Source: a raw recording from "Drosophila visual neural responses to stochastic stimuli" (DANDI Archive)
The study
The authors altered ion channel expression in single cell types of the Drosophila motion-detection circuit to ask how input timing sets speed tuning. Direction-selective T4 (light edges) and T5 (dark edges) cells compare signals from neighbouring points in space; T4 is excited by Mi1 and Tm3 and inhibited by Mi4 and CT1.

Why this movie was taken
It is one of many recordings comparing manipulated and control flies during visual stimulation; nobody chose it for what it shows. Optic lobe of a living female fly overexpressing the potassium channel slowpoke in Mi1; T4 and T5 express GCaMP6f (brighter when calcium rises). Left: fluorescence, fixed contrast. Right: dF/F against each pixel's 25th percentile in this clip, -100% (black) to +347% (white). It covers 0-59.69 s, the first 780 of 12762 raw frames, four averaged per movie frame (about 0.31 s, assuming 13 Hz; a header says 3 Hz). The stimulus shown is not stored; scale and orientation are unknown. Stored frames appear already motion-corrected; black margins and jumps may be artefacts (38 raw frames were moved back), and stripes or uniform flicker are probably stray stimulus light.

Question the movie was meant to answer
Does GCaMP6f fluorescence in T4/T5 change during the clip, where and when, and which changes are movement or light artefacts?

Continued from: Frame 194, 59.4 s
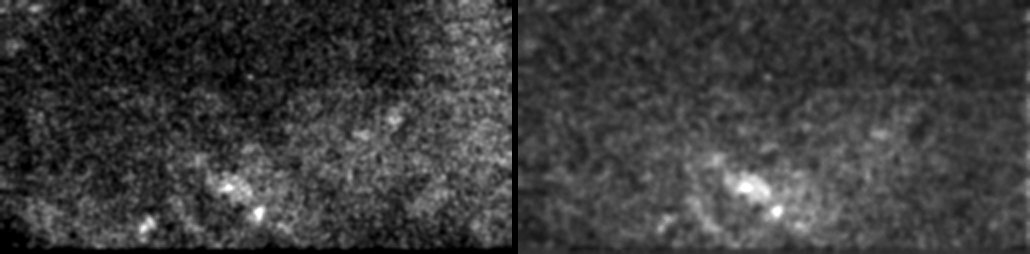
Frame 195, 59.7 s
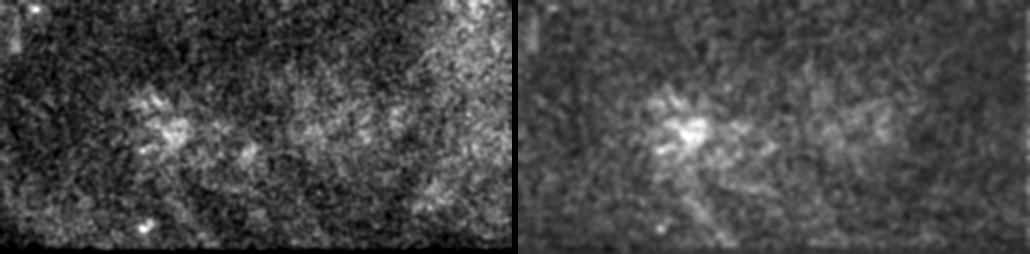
The fifth T4/T5 response is still spreading toward the upper border as the clip ends. The lobed patch and compact spot bright at 59.4 s have given way to a branched cluster with raised dF/F farther along, with faint strands running from it toward the lower border and a diffuse glow toward the dense neuropil. The cluster lies close to where the first response stood at 11.7 s, 48 s earlier, so the same cells are probably being excited in the same order by a repeated edge.

The upper third fills in and the far-edge spot returns, while the process near the lower border keeps its place, so the tissue is essentially where it was.

Over the clip, T4 and T5 are silent except during five brief sweeps. The first, second and fifth run toward the upper border; the third and fourth run away from it along a neighbouring strip, as groups preferring opposite directions would. The dense neuropil stays nearly flat. T4 and T5 clearly respond to the stimulus in this Mi1-slowpoke fly, but whether slowpoke alters their speed tuning cannot be judged here.

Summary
T4 and T5 detect motion by comparing signals from neighbouring points; in T4, Mi1 and Tm3 excitation is timed against Mi4 and CT1 inhibition. Slowpoke overexpression probably reshapes Mi1's depolarisation, while GCaMP6f reports the calcium that results in T4/T5. For most of the minute these neurons stay near resting calcium: dF/F is flat, for example, at 25.8 and 36.0 s, and the dense neuropil shows no clear response throughout.

Five responses interrupt this, at about 10.5–13.2, 23.1–25.2, 33.5–36.0 and 45.5–47.7 s, and from 58.8 s to the end. In each, compact processes light in turn and decay, so activity sweeps across the field in about 2 s. The first, second and fifth sweeps run toward the upper border; the third and fourth start there, on a neighbouring strip, and run inward. The fifth repeats the first 48 s later at the same places. Five other flies, including a control, flare at nearly the same times, two without large displacement. A shared moving stimulus is therefore the likely cause, with light edges exciting T4 and dark edges T5.

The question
Yes. GCaMP6f fluorescence rises and falls in T4/T5 processes of the weakly labelled interior during the five sweeps, most strongly at 10.8–12.9, 24.0–24.9, 34.2–35.4, 45.5–47.1 and 59.1–59.7 s. Where they can be seen, landmarks mostly keep their place and sharpness while the sites flare, so movement explains little of it. The image jumps and black or dim zones are alignment artefacts, probably triggered by the flares themselves; a small tilt cannot be excluded. The slow background steps, brighter from about 13 to 22 s and 36 to 46 s, are probably stray screen light, and the bright lower strip is an edge artefact. The process near the lower border brightens lastingly from about 54 s, which may be calcium or slow focus drift. Slowpoke's effect cannot be judged without stimulus timing and matched controls.

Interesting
1. The background is brighter after the first and third responses and darker after the second and fourth, in all six flies. This suggests light edges (T4) alternating with dark edges (T5). The timing is secure, the assignment moderately so. Stimulus timestamps would confirm it.

2. Opposite sweeps use neighbouring strips, and a light and a dark sweep in the same direction share one. T4 and T5 terminals with the same preferred direction share a lobula plate layer (PMC5582866), so these strips may be two such layers. Confidence is moderate, since the anatomy is not recorded. Edges in four directions in the same fly would test it.

3. The presumed T4 responses are still strong here, and light sweeps exceed dark ones in this fly and in the control. Extra slowpoke in Mi1 therefore does not abolish T4 responses, but one fly and one apparent speed cannot reveal a shift in speed tuning. Edges at several speeds in Mi1-slowpoke and control flies would decide.

